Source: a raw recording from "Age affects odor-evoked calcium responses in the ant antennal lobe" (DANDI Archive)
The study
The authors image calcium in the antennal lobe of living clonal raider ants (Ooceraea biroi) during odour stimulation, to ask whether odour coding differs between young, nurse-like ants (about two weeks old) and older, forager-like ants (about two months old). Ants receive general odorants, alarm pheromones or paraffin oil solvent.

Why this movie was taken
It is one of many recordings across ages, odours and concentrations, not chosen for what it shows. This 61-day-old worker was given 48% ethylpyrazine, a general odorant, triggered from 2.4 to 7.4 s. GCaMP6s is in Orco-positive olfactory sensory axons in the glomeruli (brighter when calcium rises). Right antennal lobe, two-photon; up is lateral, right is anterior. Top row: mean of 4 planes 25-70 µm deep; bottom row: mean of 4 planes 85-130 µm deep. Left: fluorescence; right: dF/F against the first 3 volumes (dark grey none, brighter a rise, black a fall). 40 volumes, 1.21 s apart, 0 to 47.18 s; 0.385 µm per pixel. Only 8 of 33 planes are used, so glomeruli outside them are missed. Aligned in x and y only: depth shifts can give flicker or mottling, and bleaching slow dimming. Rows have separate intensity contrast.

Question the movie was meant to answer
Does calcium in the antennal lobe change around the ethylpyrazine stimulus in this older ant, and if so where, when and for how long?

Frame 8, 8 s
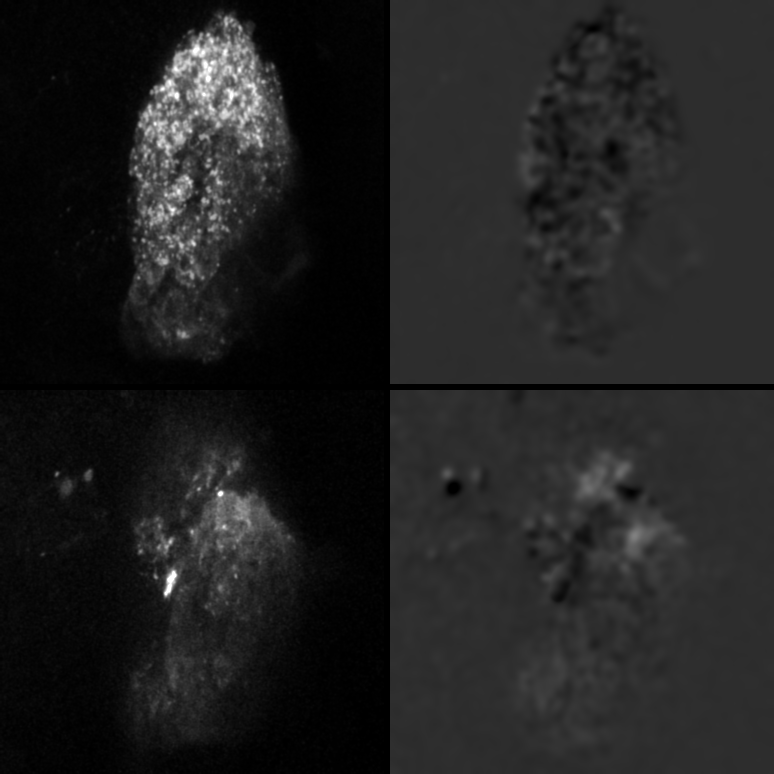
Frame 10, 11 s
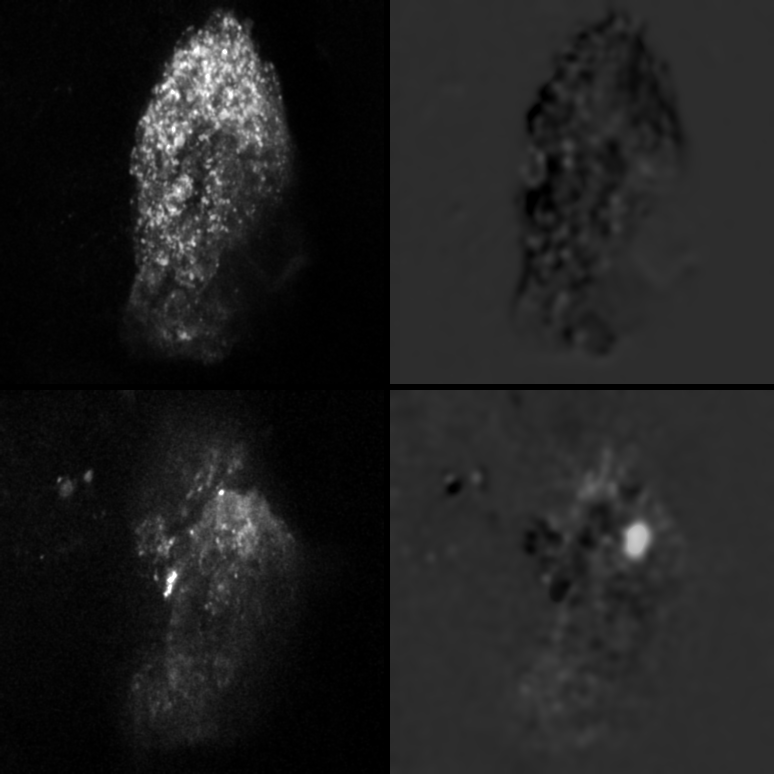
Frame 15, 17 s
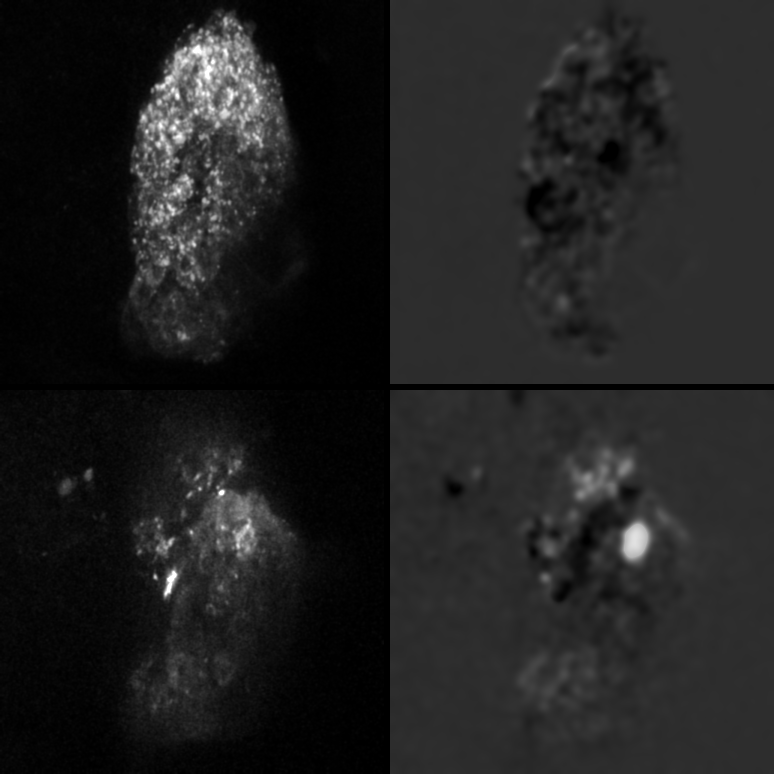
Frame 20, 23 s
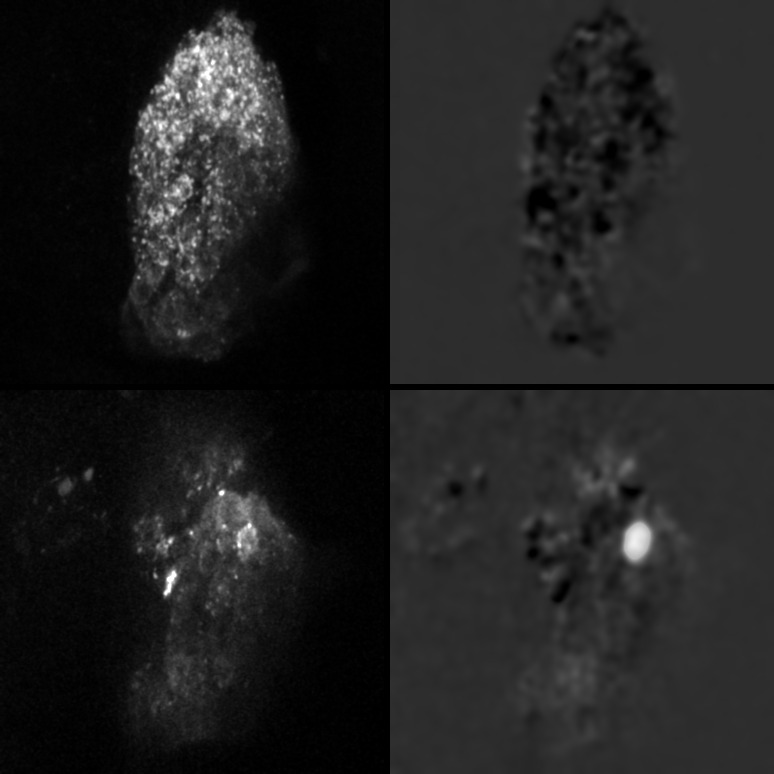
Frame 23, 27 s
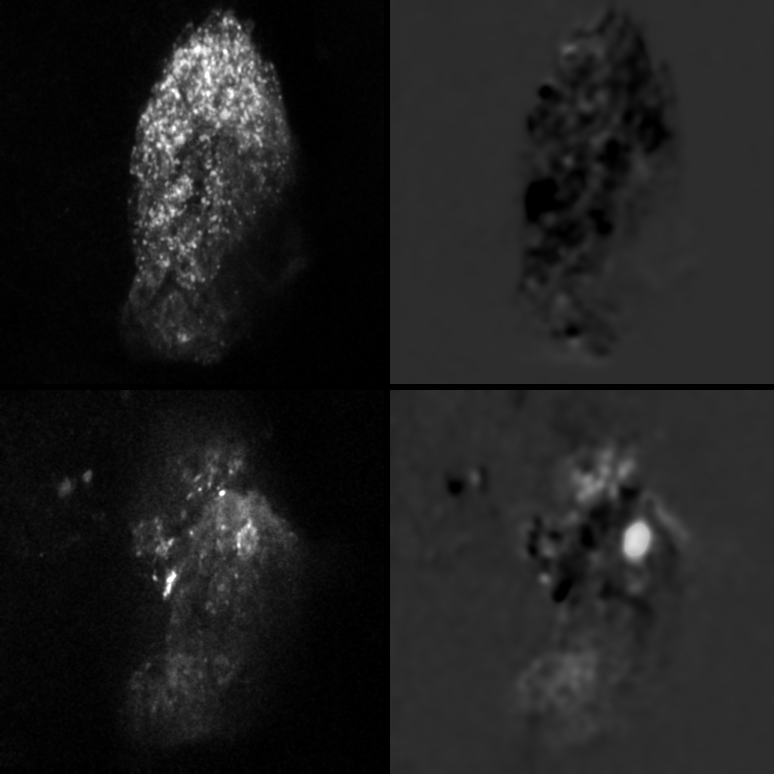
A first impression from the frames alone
One glomerulus's sensory terminals hold raised calcium for at least 36 s after a 5 s odour command. Seen: a sharply bounded oval brightens from about 8 s, is strong by 11 s, peaks near 22 s (earlier notes give nearly 220% over baseline) and is still about 135% up at 47 s, about 40 s after the trigger ended. It keeps its place while the lateral strands come and go. Established: GCaMP6s decay takes roughly one to a few seconds, so indicator decay alone cannot explain this. Inference: calcium keeps entering because ethylpyrazine lingers, the receptor adapts little or unbinds slowly, or the terminals clear calcium slowly. The notes report that isopropanol at the same site in this ant recovers quickly, which points to the odour or receptor more than to the terminals.

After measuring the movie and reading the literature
An ant smell response outlasting its odour pulse
In four of four recordings from three old raider ants, one small spot in the smell centre was still bright about 40 seconds after a five-second command to deliver ethylpyrazine ended, but whether the odour itself lingered is unknown.

Sensory axons carrying one receptor generally converge on one glomerulus, so a bright glomerulus reports one input channel. First, what is missing: no odour concentration trace, no solvent movie, and no correction for depth motion. The cause is therefore untested.

What is seen is firm in the main movie. An oval about 14 µm across, with strands entering it, stands out in fluorescence. It is quiet until 7.3 s, rises by 8.5 s, peaks at 2.1 above baseline at 22 s and is still 1.3 above at 47 s, while its surround is flat. Random locations reach 0.33 at most, against 1.62. Frames are not repeated or saturated and the oval does not move sideways.

A lasting compact rise occurs in 4 of 4 ethylpyrazine movies from three ants, all old and all at 48%. It is the same registered site in both trials of the first ant. In the other two ants it is a comparable position only. The slow onset is confined to the first ant; the others begin at 4.8-6.0 s.

Depth drift weakens the sizes. Slow motion components fit 48-88% of the four traces, the repeat's centroid moves 4 px, and one off-target spot in another ant rises to 1.9 from about 33 s without odour locking. An isopropanol movie also has a lasting spot elsewhere. I read these as drift, without proof. Averaging planes 15 µm apart could turn drift into brightness, but would not time a rise to the odour four times out of four.

Indicator decay alone does not fit a signal that grows for over ten seconds. Isopropanol at the mapped site recovers to half in six seconds (1 of 1 movie). This supports the first reader's view that these terminals can recover, but weakly: that response is about 3.5 times smaller and lies within a broader activation. Prolonged input is then likelier than slow clearance. Lingering odour and slow receptor shut-off cannot be separated, because no ethylpyrazine glomerulus that recovers quickly was found as an internal control.

The source paper counts ethylpyrazine-responsive glomeruli and states that it activated none of its six focal ones; in the text read, the late plateau is not measured. The nearest work opened shows fly receptor neurons firing for minutes after particular ligands, and prolonged axon calcium is a recognised class in flies. What remains new is an ant instance with ethylpyrazine, not a mechanism. I score it a new case of a known kind.

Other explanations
1. Depth drift alone: about 10%. For: planes are 15 µm apart and the glomerulus about 14 µm wide; drift proxies fit 48-88% of the traces; and compact lasting rises occur elsewhere without odour locking: one in rec_16043239 starts after 33 s and reaches 1.9, and one in the isopropanol movie starts at about 12-14 s and stays near 0.37. I ascribe these two to drift, but that is inference; if they are neural, lasting signals are not special to this site or odour. Against: onset during or just after the command in 4/4, flat annulus, fixed position in the main movie, no such rise with isopropanol in the same ant.
2. Indicator decay alone: does not fit. dF/F climbs for over 10 s then falls with a time constant near 45 s in the main movie; GCaMP6s kinetics of seconds are established knowledge.
3. Slow clearance in these terminals: less likely. Isopropanol falls by half in 6 s at the mapped site, but that signal is about 3.5 times smaller in dF/F and lies in a broad activation strongest about 26 px (10 µm) away, so scattered light or amplitude-dependent clearance is not excluded.
4. Lingering odour against slow receptor: not separable. The repeat's second site rose fast and fell from 0.44 to 0.27, but it is a bright structure sensitive to depth.
5. Air-switch or solvent response: unlikely, since Methods report a stable paraffin-oil control first; no such movie was available to me.

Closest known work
Nearest: PMC4735300 (opened). Fly Or42b neurons fire for minutes after a 0.5 s pulse of methyl 2-propenoate or methyl propionate, while other activators stop in 2-6 s; it mentions a similar class of pyrazine ligands for Or33a and Or59b. Same: ligand-specific prolonged receptor-neuron response. Differs: fly spikes, with masking tests. What is left as new: an ant, axon calcium in one glomerulus, ethylpyrazine; the cause is undecided here. Others: PMC5960692 (opened), fly receptor axons classed on, off or prolonged (median 27% prolonged), most glomeruli returning within the 20 s record. PMC4994068 (opened), sustained firing after strong pulses, sharpened at terminals by GABA receptors. PMC9925048 (opened), delayed firing motifs in locust receptor neurons. PMC2841603 (opened), carpenter ant projection neurons with returns over several seconds and some prolonged tonic parts. PMC3787389 (opened), no match for pyrazine or prolonged. PMC10334690, recalled as the earlier raider ant imaging paper, could not be opened, so an earlier report in this ant is not excluded.

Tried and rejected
Repeated frames, saturation, xy drift and a random-location null do not explain the main-movie rise. Projection and processing: each bottom panel is a mean of 4 planes 15 µm apart, so it can dilute or merge glomeruli at different depths, and with uncorrected depth motion it can turn drift into brightness change; it would not by itself lock a rise to the odour in 4/4 movies. The dF/F display was bypassed by measuring fluorescence after undoing the gamma. Excerpting hides 25 of 33 planes and ends at 47 s, so 'one glomerulus' holds only for the sampled planes. Internal control for odour clearance: no transient ethylpyrazine patch over 150 px was found (0, 18, 101 and 165 transient pixels in total in the four movies), while the same test found 2,526 with isopropanol; it also found 137 lasting pixels with isopropanol. The top row of rec_16046935 was rejected for motion (xy jumps to 90 px).

